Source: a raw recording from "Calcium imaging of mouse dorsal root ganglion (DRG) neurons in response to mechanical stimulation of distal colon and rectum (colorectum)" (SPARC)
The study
The authors image whole dorsal root ganglia (DRGs), T12 to S1, kept connected to the mouse colorectum ex vivo. They stimulate the colorectum mechanically (distension, mucosal shear), then chemically (acidic hypertonic solution, inflammatory soup), to find which neurons respond and in which ganglia.

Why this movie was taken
It is one of many recordings, made to collect neural responses ganglion by ganglion. This is the S1 DRG of a 17.5-week female, zymosan group. From the file name, the stimulus is probably graded colorectal distension (steps from 15 to 60 mmHg); onset times are not recorded. VGLUT2 sensory neurons express GCaMP6f (brighter when calcium rises); only a small share of a ganglion's neurons serve the colon. Widefield; 175 frames over about 35 s, one kept in 12 of 2100, so brief events can be missed. Scale not recorded. Top: fluorescence, reduced in size. Bottom: same field, aligned, each spot's rise over baseline relative to its surroundings (black none, white 4%), lightly smoothed. It hides field-wide changes; movement, focus shifts or debris can light it up, and rings or crescents are probably dust.

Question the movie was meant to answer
Do any neurons in this ganglion change calcium during the recording, and if so, which and when?

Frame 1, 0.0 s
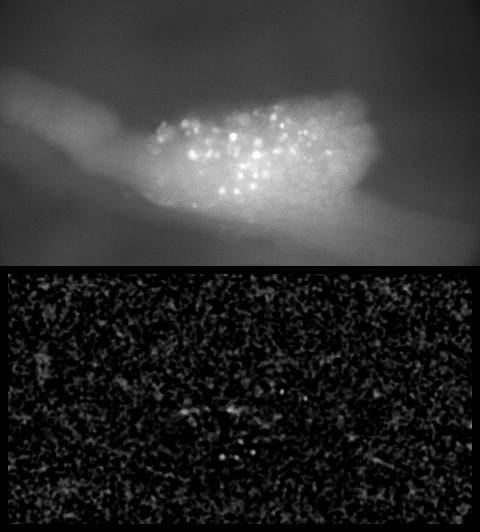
The ganglion holds the cell bodies of sensory neurons that link the pelvic organs, skin and muscle to the sacral spinal cord. Each neuron sends one axon that splits, one branch to the periphery and one into the cord through the dorsal root; the pale tapering cords at the two ends of the ganglion are probably that root and the spinal nerve. When the colorectal wall stretches, mechanosensitive endings depolarise and fire. Spikes that invade the soma open voltage-gated calcium channels, and GCaMP6f brightens, typically rising quickly and decaying over a second or so. The probable distension steps would test which few somata belong to stretch-sensitive colonic afferents, and at what pressure they join in.

At this moment most of the ganglion looks quiet. A few dozen VGLUT2 somata stand out above a diffuse glow from out-of-focus cells, but resting brightness reflects indicator level, depth and health as well as calcium, so it does not mark them as active. Four somata in a cluster near the ganglion's lower middle, and two small ones nearer its upper edge, sit slightly above their baseline. They may have raised calcium already, but early bleaching of bright cells or a slight focus offset could give the same small excess. Broader smudges beside other bright somata look more like movement.

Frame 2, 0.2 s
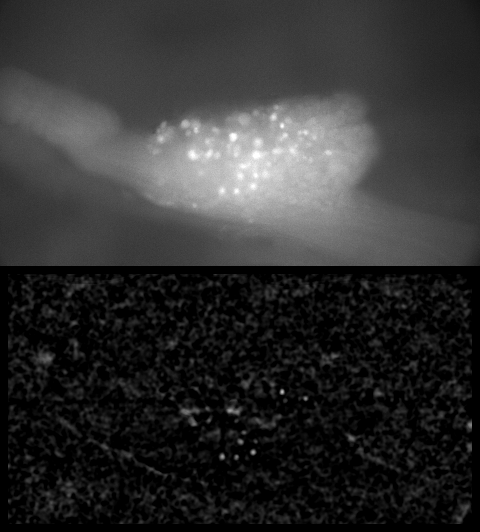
No neuron clearly starts a new calcium response in this interval. The same four somata in the lower-middle cluster and the two small ones near the upper edge stay slightly above baseline. That makes random camera noise an unlikely cause, but 0.2 s is too short to separate a calcium signal from bleaching or a focus offset. A GCaMP6f transient after a burst of spikes could easily outlast this gap. If those neurons had fired just before recording began, their signal should fall over the next second or so, whereas steady firing would hold it up.

The ganglion itself does not move measurably between these two moments. A thin line along the lower border of the tapering cord and ganglion, a fainter one along the opposite cord, and crescents beside bright somata therefore more likely show that the tissue sits slightly off its usual position. Calcium entering active axons would brighten a strand within the nerve rather than trace its outer edge, so this is not good evidence of afferent firing.

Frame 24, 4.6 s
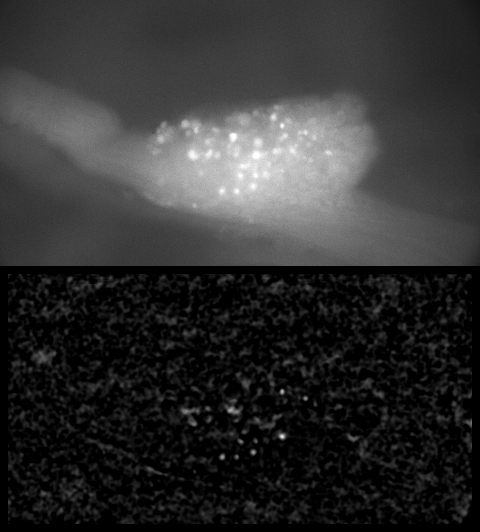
One neuron has probably just fired. A soma-sized spot appears beside the lower-middle cluster, on the side away from the tapering cord. It was absent at 3.8 s and by 4.6 s is the strongest local rise in the ganglion, near the 4% ceiling. The cell barely stands out in raw fluorescence, as expected for a neuron with low resting calcium beneath out-of-focus glow, which also dilutes its true rise. A compact, rounded signal that starts while neighbouring somata hold steady fits spike-driven calcium entry better than ganglion movement. Whether it decays or persists will show if this was a brief burst or sustained firing. A colonic afferent reaching its pressure threshold is one possibility; spontaneous firing is another.

The six somata noted earlier have mostly held their small excess for over 4 s without a clear decay. That argues against one burst just before recording, leaving steady firing, slow bleaching or a focus offset.

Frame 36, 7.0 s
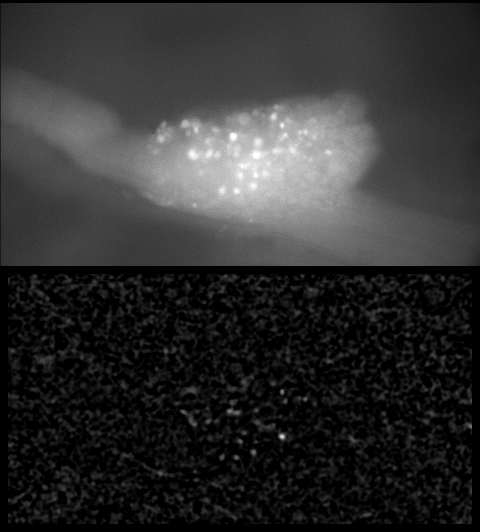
The neuron beside the lower-middle cluster is probably firing in repeated bursts. Its calcium signal dips at 5.0 s, recovers by 5.4 s, falls further by 5.8 s, then climbs to its strongest level at 6.2 to 6.6 s, about 8% above its resting light relative to surrounding tissue. The nearby somata hold almost steady through these swings, so whole-ganglion movement is an unlikely cause. Each renewed burst would reopen calcium channels before pumps and buffers had fully cleared the previous load. An intrinsically active neuron could do this, and so could an afferent driven from any of the tissues this ganglion serves.

From 6.8 to 7.0 s the ganglion shifts for the first time, after lying still since recording began. The six earlier somata and the movement-like smudges dim with that shift, which makes position or focus a likelier source of their small excess than steady firing. The firing neuron had already begun to fall by 6.6 to 6.8 s, so its decline is probably real calcium clearance. If the shift is the colorectum being filled and tugging on its nerve, this neuron's strongest firing came before it, which would count against stretch as the trigger.

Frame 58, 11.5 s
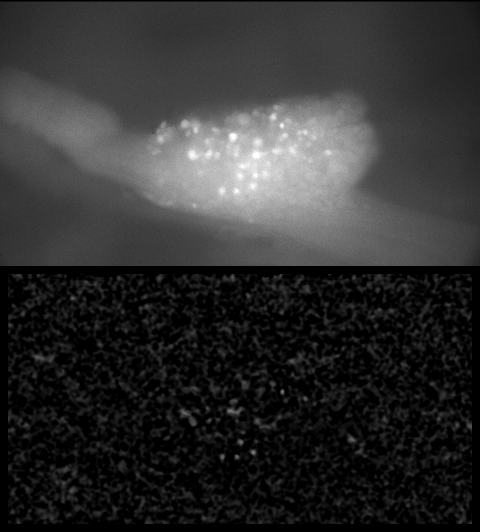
The neuron beside the lower-middle cluster ends its strong firing, then bursts again briefly. Its signal falls through 7.8 s and is close to background by 8.7 s, as calcium pumps and buffers empty the soma and GCaMP6f unbinds. A second burst begins at 9.3 to 9.5 s, peaks at 9.5 to 9.7 s at about half the height of the first, and is mostly cleared by 10.5 s. That one-second fall matches the return to baseline within 1 to 2 s reported for GCaMP6f in these somata [PMC6513768]. The neighbours hold steady throughout, so displacement does not explain it.

The ganglion stays shifted from 7.0 s until it returns by 11.5 s, when the four cluster somata brighten together; that favours position or focus over coordinated firing. The hold of about 4.5 s is close to the 5-second pressure steps used with a similar preparation [PMC6513768], so it may mark a first distension step. The responder fired more before this hold than during it, which weakens the case for a stretch-driven afferent. A very weak rise just below the cluster's outermost soma, nearest the tapering cord, at 10.9 to 11.1 s is too small to call firing.

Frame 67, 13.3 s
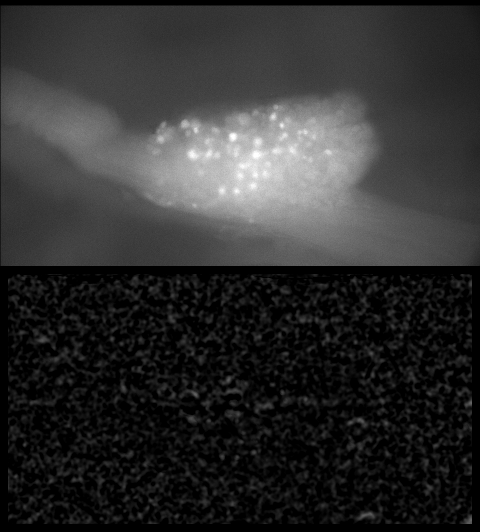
No neuron shows a convincing calcium response in this interval. The neuron beside the lower-middle cluster, which burst at about 4 to 8 s and again at 9.5 s, stays at background. Probably its drive has paused or it has adapted, though a few isolated spikes could load too little calcium to show.

The cluster somata and the small ones near the upper edge hold their excess from 11.7 to 12.9 s, while the ganglion rests near its starting position. By 13.3 s they have faded together with the line along the lower border, as the ganglion shifts a second time and further than before, leaving faint crescents around bright cells. Independent neurons would rarely stop firing in unison, and the cell that did fire took about a second to clear its calcium, whereas this loss took at most 0.4 s and included a tissue edge. That strengthens the case for position or focus and leaves one credible responder so far. If these shifts mark distension, a second and stronger step is now beginning.

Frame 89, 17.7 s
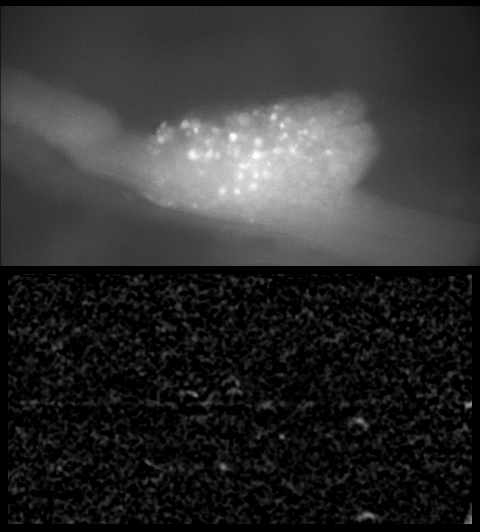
A second neuron has probably started to fire, just below the outermost soma of the lower-middle cluster, nearest the tapering cord. Its compact, soma-sized signal is faint from 15.5 s, clear by 16.5 to 16.7 s, weaker at 17.1 to 17.3 s and strongest at 17.5 to 17.7 s. The ganglion stays in one shifted position through these swings and the cluster somata remain at background, so local calcium entry is the better reading. The cell is a dim neighbour of the outermost bright soma rather than that soma itself, as expected if its resting signal is buried in out-of-focus light.

The first responder also starts firing again: its signal appears at 17.1 s, strengthens at 17.3 s, dips slightly by 17.5 s and recovers by 17.7 s, about seven seconds after its previous burst cleared. The two neurons are therefore active together. The ganglion has been held in this larger displacement since 13.3 s. If that marks a distension step, the second neuron began about two seconds into it and the first almost four, which could be slow recruitment by stretch or unrelated spontaneous activity.

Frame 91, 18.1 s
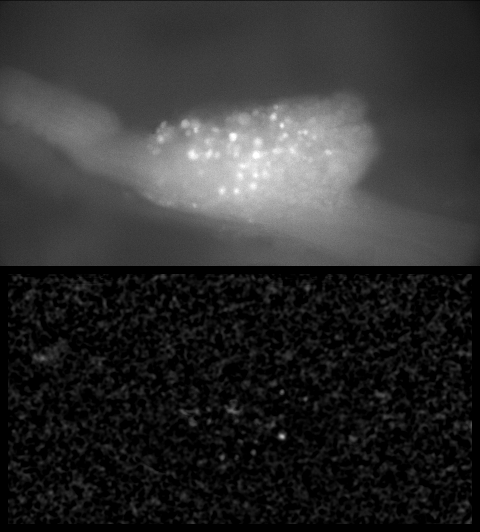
The first responder, on the far side of the lower-middle cluster, fires more strongly. Its soma-sized signal, building unevenly since 17.1 s, jumps by 17.9 s and is still strong at 18.1 s, as expected if more closely spaced spikes add calcium faster than it can be cleared. The signal is centred where the earlier bursts were, to well within a soma's width, so this is almost certainly the same cell. It survives the ganglion's return to its starting position at 18.1 s, which rearranges the other signals. The jump also comes just before that return, so release of stretch is not needed to trigger it.

The second neuron fades over the same interval but does not vanish: it is weaker at 17.9 s and fainter still at 18.1 s. A stepwise fall is what pumping and buffering would produce once firing stops, so the second neuron remains a likely responder. Faint spots return across several cluster somata and small cells near the upper edge at 18.1 s, the shared pattern I attribute to position or focus.

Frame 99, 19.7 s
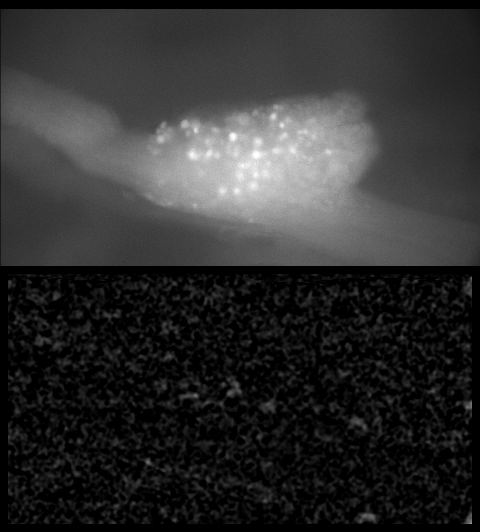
Both responders stop firing and clear their calcium. The first, on the far side of the lower-middle cluster, is strong at 18.1 s, weaker at 18.3 to 18.5 s and near background by 18.9 to 19.1 s. The second, just below the cluster's outermost soma, continues its slow fall and is lost by about 19 s. Neighbouring cluster somata become brighter meanwhile, so a shared shift or focus change does not easily explain either fall. The first neuron's bout lasted nearly two seconds, against about four for its first and one for the burst at 9.5 s. Bouts of such different lengths, one of them before any movement of the ganglion, fit irregular activity at least as well as a response to repeated stretch.

The cluster and the small somata near the upper edge hold their excess together until 19.3 s. They fade by 19.5 s, and after the ganglion shifts a third time, further again, only displaced smudges remain at 19.7 s, again pointing to position or focus.

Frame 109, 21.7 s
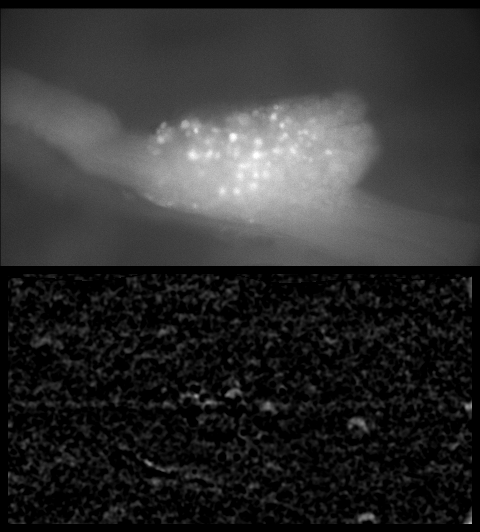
No neuron shows a convincing calcium response in this interval. Both responders, one on the far side of the lower-middle cluster and one just below its outermost soma, stay at background for the full two seconds. That fits a drive that has ended, or intermittently active cells between bursts, though isolated spikes could go undetected.

The ganglion is held in its largest displacement so far, and the other signals follow it. By 20.1 s a line returns along the lower border of the tapering cord and ganglion, and arcs sit against bright somata in the middle and upper parts of the ganglion. They hold nearly unchanged to 21.7 s, with neither the decay of a calcium transient nor the swings of repeated bursting. The cluster somata, which shared an excess at 19.1 s, now show none and look like small dark gaps, so their signal probably depends on where the tissue sits or its focus. If this displacement marks a stronger distension step, an afferent coding pressure should be firing more, and neither responder is.

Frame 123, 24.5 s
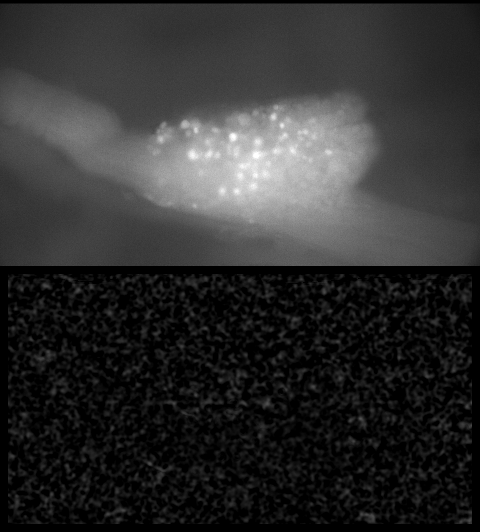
The ganglion stays quiet, with no neuron showing a convincing calcium response. The first responder, on the far side of the lower-middle cluster, has been at background for more than five seconds, still a little shorter than its earlier silence of about seven. The second, just below the cluster's outermost soma, is silent too. So neither fired during the whole displaced period from 19.7 to 24.1 s, although both had fired in the smaller one before it. If the displacements track distension, that is not how a pressure-coding afferent should behave.

The arcs on bright somata and the line along the ganglion's lower border hold almost unchanged until 24.1 s, then vanish together by 24.5 s as the ganglion returns most of the way to its starting position. The first responder took about a second to clear its calcium, whereas here tissue edge and several somata lose their signal together within 0.4 s, supporting displacement over firing. The cluster somata also lose their dark gaps without regaining an excess. A change shared across the whole ganglion would remain hidden.

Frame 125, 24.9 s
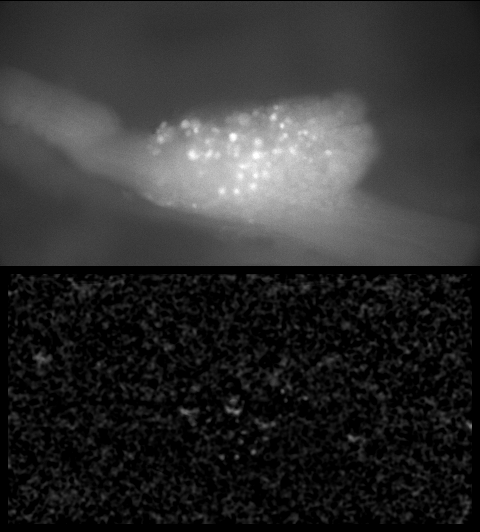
No neuron shows a convincing new calcium response. The four lower-middle cluster somata and several small cells nearer the upper edge regain a weak excess together, hinted at by 24.7 s in the cluster and clearer at 24.9 s. GCaMP6f can rise this fast, so speed alone does not exclude synchronous firing. However, the excess returns just as the ganglion settles back near its starting position and sharpens slightly, and the same group of cells has gained and lost its excess with position before. Position or focus therefore remains the better explanation, although a small calcium rise hidden within it cannot be ruled out.

Both responders stay at background, about six seconds after they last fired. The ganglion's return did not visibly make either of them fire. If the movement is the colorectum emptying after a distension step, release of stretch was not an effective stimulus for them here.

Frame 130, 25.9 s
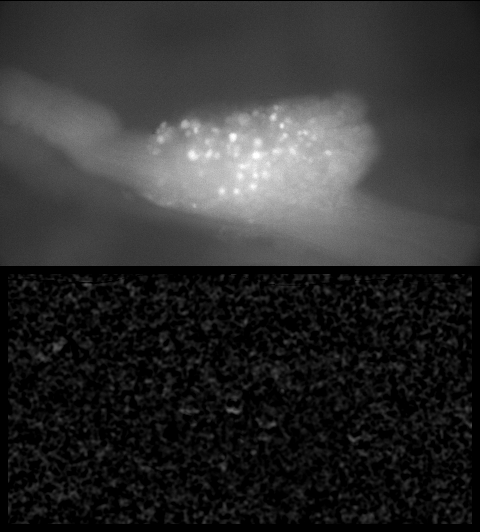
The second responder, just below the lower-middle cluster's outermost soma, is probably beginning to fire again after some six quiet seconds. A faint, soma-sized rise appears there by 25.6 s and holds to 25.9 s, while the ganglion rests near its starting position. It is weak, so on its own it would not be convincing, but it sits where the cell fired at 15.5 to 18 s.

The cluster somata and small cells nearer the upper edge keep a weak, uneven excess until 25.7 s, then mostly lose it together by 25.9 s. The second responder keeps its signal through that change, which separates it from the shared pattern. A shared loss within 0.2 s is also faster than pumping, buffering and GCaMP6f unbinding would readily allow, so position or focus again explains the cluster better than firing.

The first responder, on the far side of the cluster, stays at background, now about seven seconds after its last bout. This matches its earlier silence, so it cannot tell intermittent activity from a drive that has ended.

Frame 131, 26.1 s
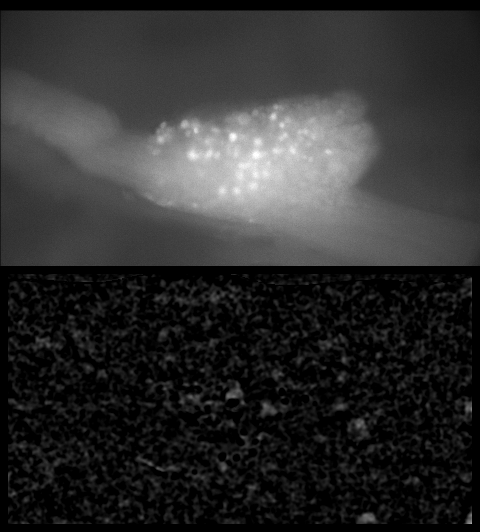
The second responder, just below the lower-middle cluster's outermost soma, keeps firing as the ganglion makes its largest shift so far. Its signal strengthens slightly from 25.9 to 26.1 s and stays in place while the cluster somata, and several small cells nearer the upper edge, turn into dark gaps. Signals that depend on position reverse with this shift, and this one does not, so calcium entry is the better reading. It was already present before the tissue moved, so the movement did not start it.

The dark gaps form within 0.2 s, and their cells look slightly softer in raw fluorescence. Pumping and buffering would hardly empty so many neurons of calcium at once, so softer focus or displacement, which spreads their light into surrounding tissue, is likelier. A broad patch appears near the ganglion's far end. A neuron starting to fire could brighten this fast, but a similar patch appears outside the ganglion, where no somata are visible, so dust displaced relative to the tissue is more likely. The first responder remains at background, over seven seconds after its last bout.

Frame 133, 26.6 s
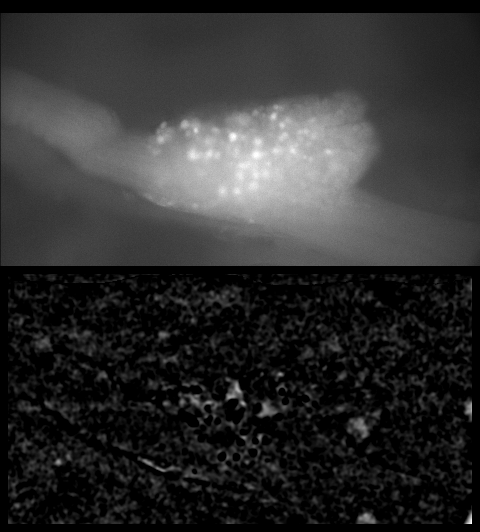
The second responder, just below the lower-middle cluster's outermost soma, reaches a small peak and begins to decline. Its signal is strongest near 26.4 s and already weaker at 26.6 s, whereas the patches and rims that follow the ganglion's displacement are still growing. Opposite trends within the same tissue favour calcium entry followed by clearance, though blur and a neighbouring pale rim make its true size uncertain.

The ganglion is moving further out of focus. Dark gaps now cover most of the bright somata, from the lower-middle cluster through the middle of the ganglion to the upper edge. They spread by 26.4 s and are more numerous at 26.6 s, as the cells soften in raw fluorescence and pale rims appear between them. Blur moves light from each soma into its surroundings, producing this pattern, whereas a shared fall in resting calcium would not soften cell outlines or strengthen the line along the lower border. The broad patch near the far end persists, and so does its counterpart outside the ganglion, which supports displaced dust. The first responder stays at background, nearly eight seconds after its last bout, though blur would make a weak burst harder to detect.

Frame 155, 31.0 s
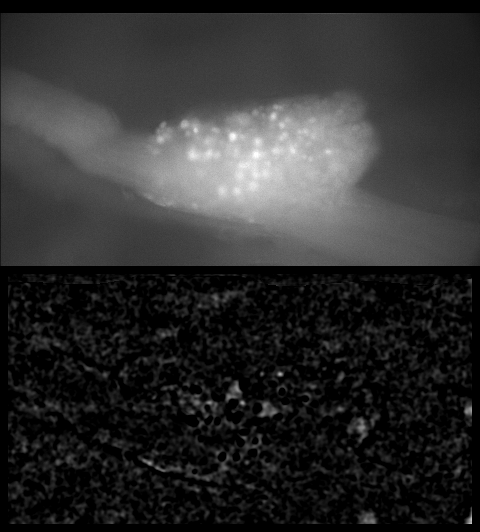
The second responder, just below the lower-middle cluster's outermost soma, falls nearly to background by 27.2 s and then fires again. Its signal returns by 28.2 s and fluctuates, strongest near 29.6 s, up to 31.0 s. A pale rim beside the neighbouring soma overlaps it, so its size is uncertain. But the ganglion is held in one displaced, defocused position throughout, and rims and patches elsewhere stay almost level, so a swing from near nothing to clearly raised is probably calcium. Renewed spikes would reload the soma each time before it had fully cleared.

If this longest reach of the ganglion marks the strongest distension step, the neuron resumed its firing about two seconds into it, much as it did in the displacement that began at 13.3 s. It was silent in the one between, so a simple pressure response still does not fit.

The first responder has now been at background for about twelve seconds, longer than its previous silence of about seven, though blur could hide a weak burst. The patch near the ganglion's far end and a tiny spot among the upper-edge cells persist without decay or swings, so neither is good evidence of firing.

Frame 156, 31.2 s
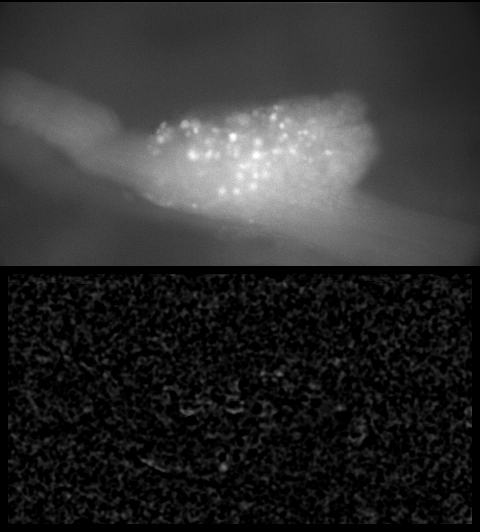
The second responder, just below the lower-middle cluster's outermost soma, stays active as the ganglion moves back. Its compact, rounded signal is about as strong at 31.2 s as at 31.0 s, although the pale rims that surrounded it have largely gone. A signal made by blur or displaced light should have gone with them, so this strengthens the case that the neuron was firing during the displaced period and still is. Crescents lie on the lower side of larger bright somata, but the adjacent cluster soma has no matching spot.

The ganglion has returned nearly to its starting position within 0.2 s, after being held away for about five seconds. Somata sharpen in raw fluorescence, and most dark gaps and pale rims vanish. This supports blur rather than a calcium fall. The far-end patch and its counterpart outside the ganglion fade together, as displaced dust would. The first responder stays at background.

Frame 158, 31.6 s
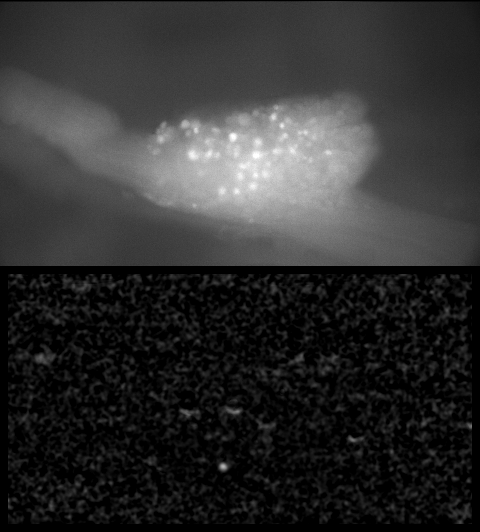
The second responder, just below the lower-middle cluster's outermost soma, fires more strongly. Its calcium signal climbs from 31.2 s through 31.4 s and is the strongest local rise in the ganglion by 31.6 s, as expected if successive spikes reopen calcium channels faster than pumps and buffers clear each load. Over the same 0.4 s, the line along the lower border disappears and the cluster's remaining dark gaps fill in, so the neuron brightens as nearby signs of displacement fade. Crescents on larger bright somata persist, so some displacement remains, but this signal is round and soma-sized.

This makes the second responder secure, and separate from the first, which stays at background. Its rises at 15.5 to 18 s, 25.6 to 26.6 s and 28 to 31 s were centred on the same spot, so they were probably the same cell. Its firing carries on and grows once the ganglion has returned. If the colorectum has just been emptied, that is an after-discharge or activity independent of stretch.

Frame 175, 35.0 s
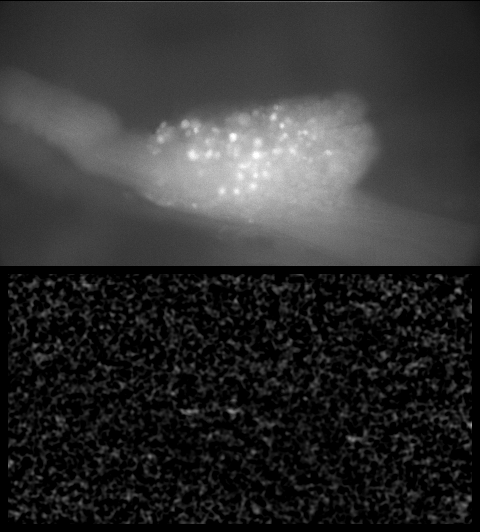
The second responder, just below the lower-middle cluster's outermost soma, keeps firing in repeated bursts after the ganglion has come back to rest. Its calcium signal falls by 32.0 to 32.2 s, recovers almost fully by 32.4 to 32.6 s, drops to under half by 33.4 s, climbs again to a clear peak at 34.0 to 34.2 s, and is lost by 35.0 s. Each burst would reload the soma before pumps and buffers empty it. Crescents elsewhere hold nearly constant through these swings, so a shared shift is not the cause. At least one crescent matches no bright soma, so they are probably dust rather than displaced soma light.

The first responder shows no renewed firing. Across the recording the ganglion was held away from rest four times, for about 4.5 to 5 s each and further each time, and moved back between. That matches the four rising 5-second pressure steps published for a similar preparation [PMC6513768], so these were probably the distension steps. The first neuron fired most before any of them and not at all in the last two. The second was silent in the third step and active after the fourth. Neither follows pressure as a graded colonic afferent should, so spontaneous firing, or drive from elsewhere, is likelier.

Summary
The S1 ganglion holds sensory-neuron somata whose axons link peripheral tissues, including the colorectum, to the spinal cord. When peripheral endings depolarise, spikes can invade the soma and open calcium channels, so GCaMP6f brightens. Pumps and buffers then clear the calcium.

Most of the ganglion stayed quiet. One dim neuron on the far side of the lower-middle cluster fired in three bouts: from 4.2 s to about 8.5 s (strongest at 6.2–6.6 s), at 9.3–10.5 s, and at 17.1–18.9 s. A second dim neuron, just below the cluster's outermost soma, fired at about 15.5–18.5 s, probably at 25.6–26.8 s, and from about 28 s to 34.6 s, strongest at 31.6 s.

The ganglion was held away from rest four times, at about 7.0–11.3, 13.3–18.0, 19.7–24.4 and 26.1–31.1 s, further each time. The bright cluster somata gained and lost small signals with these shifts and became dark gaps in the last. Displacement and focus explain this better than shared firing.

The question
Largely answered: two neurons credibly change calcium, the first at 4.2–8.5, 9.3–10.5 and 17.1–18.9 s, the second at about 15.5–18.5, 25.6–26.8 and 28–34.6 s. Each one's signals keep to a single soma-sized spot and swing while neighbours hold steady. Both are silent at 13.3, 21.7, 24.5 and 35.0 s. The second neuron is least certain between 25.6 and 31 s, when it is weak or partly hidden by blur. Weak, brief or ganglion-wide responses could be missed.

The stimulus times were not recorded, but the four growing displacements match the 5-second steps to 15, 30, 45 and 60 mmHg of a published protocol [PMC6513768], so they probably mark distension. On that reading neither neuron follows pressure: the first fires before any step and not in the last two, and the second skips the third and continues after the fourth. Neither looks like a simple stretch-driven afferent, though tracing from the colon would be needed to exclude one.

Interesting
1. Both responders are dim at rest, while none of the brightest somata responds convincingly. Bright cells may carry more indicator, sit nearer focus or have raised resting calcium; dim cells may simply reveal transients better. Confidence is low with two cells. Stimulating the nerve electrically and comparing each soma's response with its resting brightness would test this.

2. The ganglion's movement may be a built-in stimulus record. Two other distension recordings from this mouse show the same four growing displacements, and a shear recording shows one long one, so the colorectum probably tugs the ganglion through its nerve. Confidence is fairly high. Recording pressure alongside displacement would confirm it.

3. Both neurons may be spontaneously active. The first began about 2.6 s before the first displacement, and in another distension recording of the same ganglion it showed no clear response, though the focal plane may differ. Spontaneous firing has been imaged in ganglia supplying inflamed tissue and was stopped by blocking the nerve [PMC11017743], and this mouse is in the zymosan group. Confidence is moderate for activity unrelated to distension, low for inflammation as its cause. Recording at rest, then blocking the nerve, would show whether the drive comes from the periphery.

